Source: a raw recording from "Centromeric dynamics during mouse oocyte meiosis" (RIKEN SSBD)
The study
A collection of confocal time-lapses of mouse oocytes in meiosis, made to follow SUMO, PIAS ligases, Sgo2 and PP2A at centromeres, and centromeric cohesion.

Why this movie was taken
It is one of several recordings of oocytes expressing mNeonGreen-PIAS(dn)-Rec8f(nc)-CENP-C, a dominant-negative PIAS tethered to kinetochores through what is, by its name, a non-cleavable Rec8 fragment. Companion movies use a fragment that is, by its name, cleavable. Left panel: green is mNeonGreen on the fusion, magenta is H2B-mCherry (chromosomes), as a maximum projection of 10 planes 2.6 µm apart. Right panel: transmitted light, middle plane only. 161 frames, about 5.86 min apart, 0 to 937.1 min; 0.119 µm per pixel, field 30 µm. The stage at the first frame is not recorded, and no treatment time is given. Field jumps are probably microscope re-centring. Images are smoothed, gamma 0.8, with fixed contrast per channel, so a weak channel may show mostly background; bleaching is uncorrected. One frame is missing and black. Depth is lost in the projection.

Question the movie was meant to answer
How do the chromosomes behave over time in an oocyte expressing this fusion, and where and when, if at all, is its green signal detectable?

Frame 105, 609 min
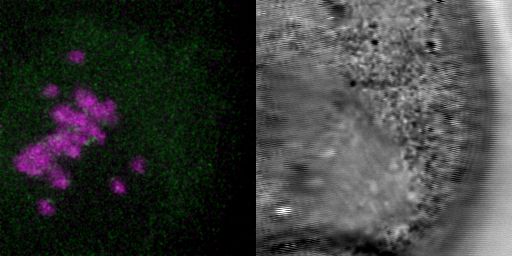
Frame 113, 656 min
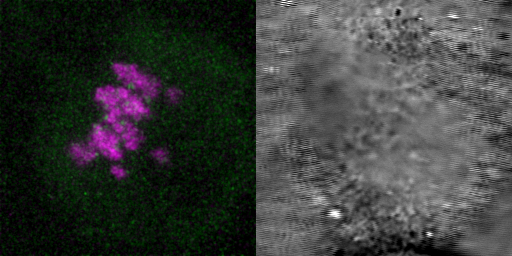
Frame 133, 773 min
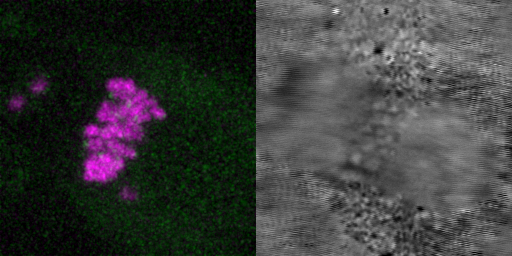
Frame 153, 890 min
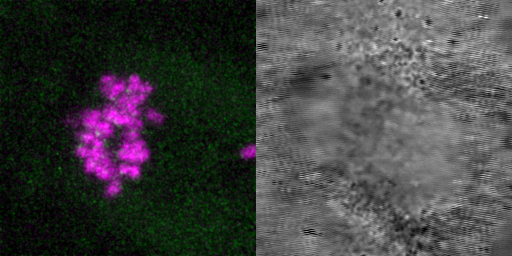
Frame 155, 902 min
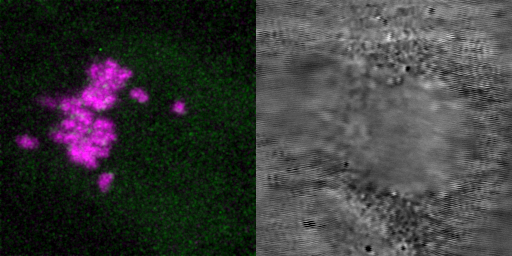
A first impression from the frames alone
Half-sized chromosome bodies repeatedly leave and rejoin the meiosis II plate for over 5 h. Frames: from 609 min to the end most H2B signal stays in a band about 14-16 µm long, while small bodies appear several to more than 10 µm off it on either side and later disappear. Earlier measurement: strays carry about 2.6% of visible H2B, against 5-6% for isolated meiosis I bivalents. Established: a single chromatid cannot biorient, and a sister pair should carry about twice this share. Inference: some chromatids have probably lost centromeric cohesion while most chromosomes remain bioriented, so the defect would be partial rather than a full collapse. Recovery to the plate is notable, because a free chromatid has no stable position there. Strays also occur in companion oocytes with either linker and no control is shown, so a PIAS effect is not established.

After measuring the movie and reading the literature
Loose half-chromosomes roam the egg's spindle for hours
In a mouse egg carrying a blocked SUMO ligase on its chromosomes, bodies with about half the DNA signal expected of a whole egg chromosome keep appearing off the lined-up chromosomes for about five hours, most likely because some sister chromatids separated too early, though what caused it was not tested.

Three tests that the claim needs could not be run: counting kinetochores on each stray, measuring DNA in the raw stack, and imaging an oocyte without the fusion. What follows is therefore strong on the observation, good on the kind of body, and silent on the cause.

After the first division a mouse egg holds twenty dyads, each two sister chromatids joined at the centromere. In live untreated oocytes they align about 150 minutes after anaphase I, having strayed up to 15 um on the way (PMC6680117).

This oocyte divides at frame 72. From frame 105, bodies lie more than 1 um off the plate in 44 of 57 frames and more than 3 um off in 26, up to five at once, last at frame 156, about 490 minutes after anaphase. They lie on both sides. One reaches about 16 um. That bodies come and go is seen; that the same one returns is inferred.

Each carries a median 2.5% of visible H2B, against 5.2% for meiosis I bivalents in the same cell, and 0.27 of a bivalent's raw signal, where a chromatid should have 0.25. Against the anaphase I dyad mean, though, the ratio is 0.67, not 0.5. In L54, bodies detached early in meiosis II carry 6.9%, above the 5% expected, so these shares are only rough; but none of its 18 detections is as small as the strays, and L54 shows no stray in 47 late frames. The maximum projection can bias shares either way but cannot create detached bodies.

Half-sized late strays recur in three of four other usable oocytes, strongly only in L41 (33 of 34 frames; L34 11 of 43; L26 10 of 29). By linker that is two of two non-cleavable and two of three cleavable, so no linker effect, and no PIAS effect, is shown by these movies.

I accept that some strays are single chromatids from early cohesion loss, at about 80%. That the loss is partial is not established: five strays imply at least three separated dyads, but chromatids could sit unseen in the plate, since plate counts vary from 15 to 32 with smoothing and green is undetected on 83 of 102 strays. About a quarter of strays have a close neighbour, so some may be stretched dyads.

Nearest opened paper: PMC12618256, where REC8 degradation frees up to four chromatids that scatter on the spindle. PIAS is already credited with keeping centromeric cohesion after anaphase I by Ding et al. 2018, as cited in PMC12436617, unread by me. What may be left as new is the five-hour back-and-forth, which needs 3D tracking and a control.

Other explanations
Likelihoods are judgements.
1. Intact dyads still congressing or losing attachment. Against: half size; normal alignment is over by ~150 min. For: normal dyads reach 15 um in prometaphase II, and the 0.67 ratio leaves room for some dimmed dyads. ~10% as the whole account.
2. Dyads stretched but still linked. For: 28 of 110 strays within 3.5 um of another. Against: the rest have no such neighbour. ~5% as the whole account, more for some pairs.
3. Chromosome fragments. Against: narrow size range near half a dyad, in four oocytes. ~3%.
4. Dyads dimmed by 2.6 um z-sampling. Against: 96% below 3.8%, whereas none of L54's 18 detections is. ~2%.
5. Cause other than PIAS inhibition: light damage, overexpressed CENP-C or Rec8 fragment, culture ageing. Not excluded; compatible with straying in 2 of 3 cleavable-linker oocytes. It concerns the cause, not the chromatid identity.

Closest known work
Nearest paper opened: PMC12618256 (passages). REC8 degradation in mouse eggs gives up to four single chromatids in 1.5 h, with scattering tracked live. Same: a few chromatids leave the MII plate. Differs: cohesin degraded directly, and counts at 1.5 h. Left as new: at most the 5 h span and apparent return, in this fusion.
PMC6680117 (opened, passages): normal timing, movement up to 15 um, then stable alignment; the yardstick.
PMC12436617 (opened, passages): single chromatids after MI exit with uninhibited separase; cites Ding 2018.
PMC8629431 (opened, passages): REC8 cleavage at the centromere and individual chromatids.
PMC5454377 (opened, passages): misaligned chromosomes in 15% of young and 45% of old MII oocytes, so some straying is expected in controls.
PMC9858517 (not opened, abstract): chromatid scattering is microtubule-dependent and restrained by actin.
Ding et al. 2018 (no PMC id, not opened).

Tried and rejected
Counting bodies in the plate: 15-32 in this oocyte depending on smoothing; cannot show how many dyads are intact.
Green foci per stray: 83 none, 19 one, 0 two. L54's 5/6/4/3 for 0/1/2/3+ come from an earlier stage and are not a matched control.
Linker as a test: straying in 2/2 non-cleavable and 2/3 cleavable oocytes; no linker effect can be claimed.
Longest linked track, 129 min: may join different bodies; not used.
L3: chromosomes left the field.
Projection: a maximum projection could place bodies nearer the plate than they are and hide some against it, but cannot create separate bodies. It could bias shares both ways: plate overlap raises a stray's share, missed focus between 2.6 um planes lowers it. Fading, display gamma (inverted) and saturation (0-70 px sampled at frames 111-151, 194 px at 161) do not produce detached bodies.

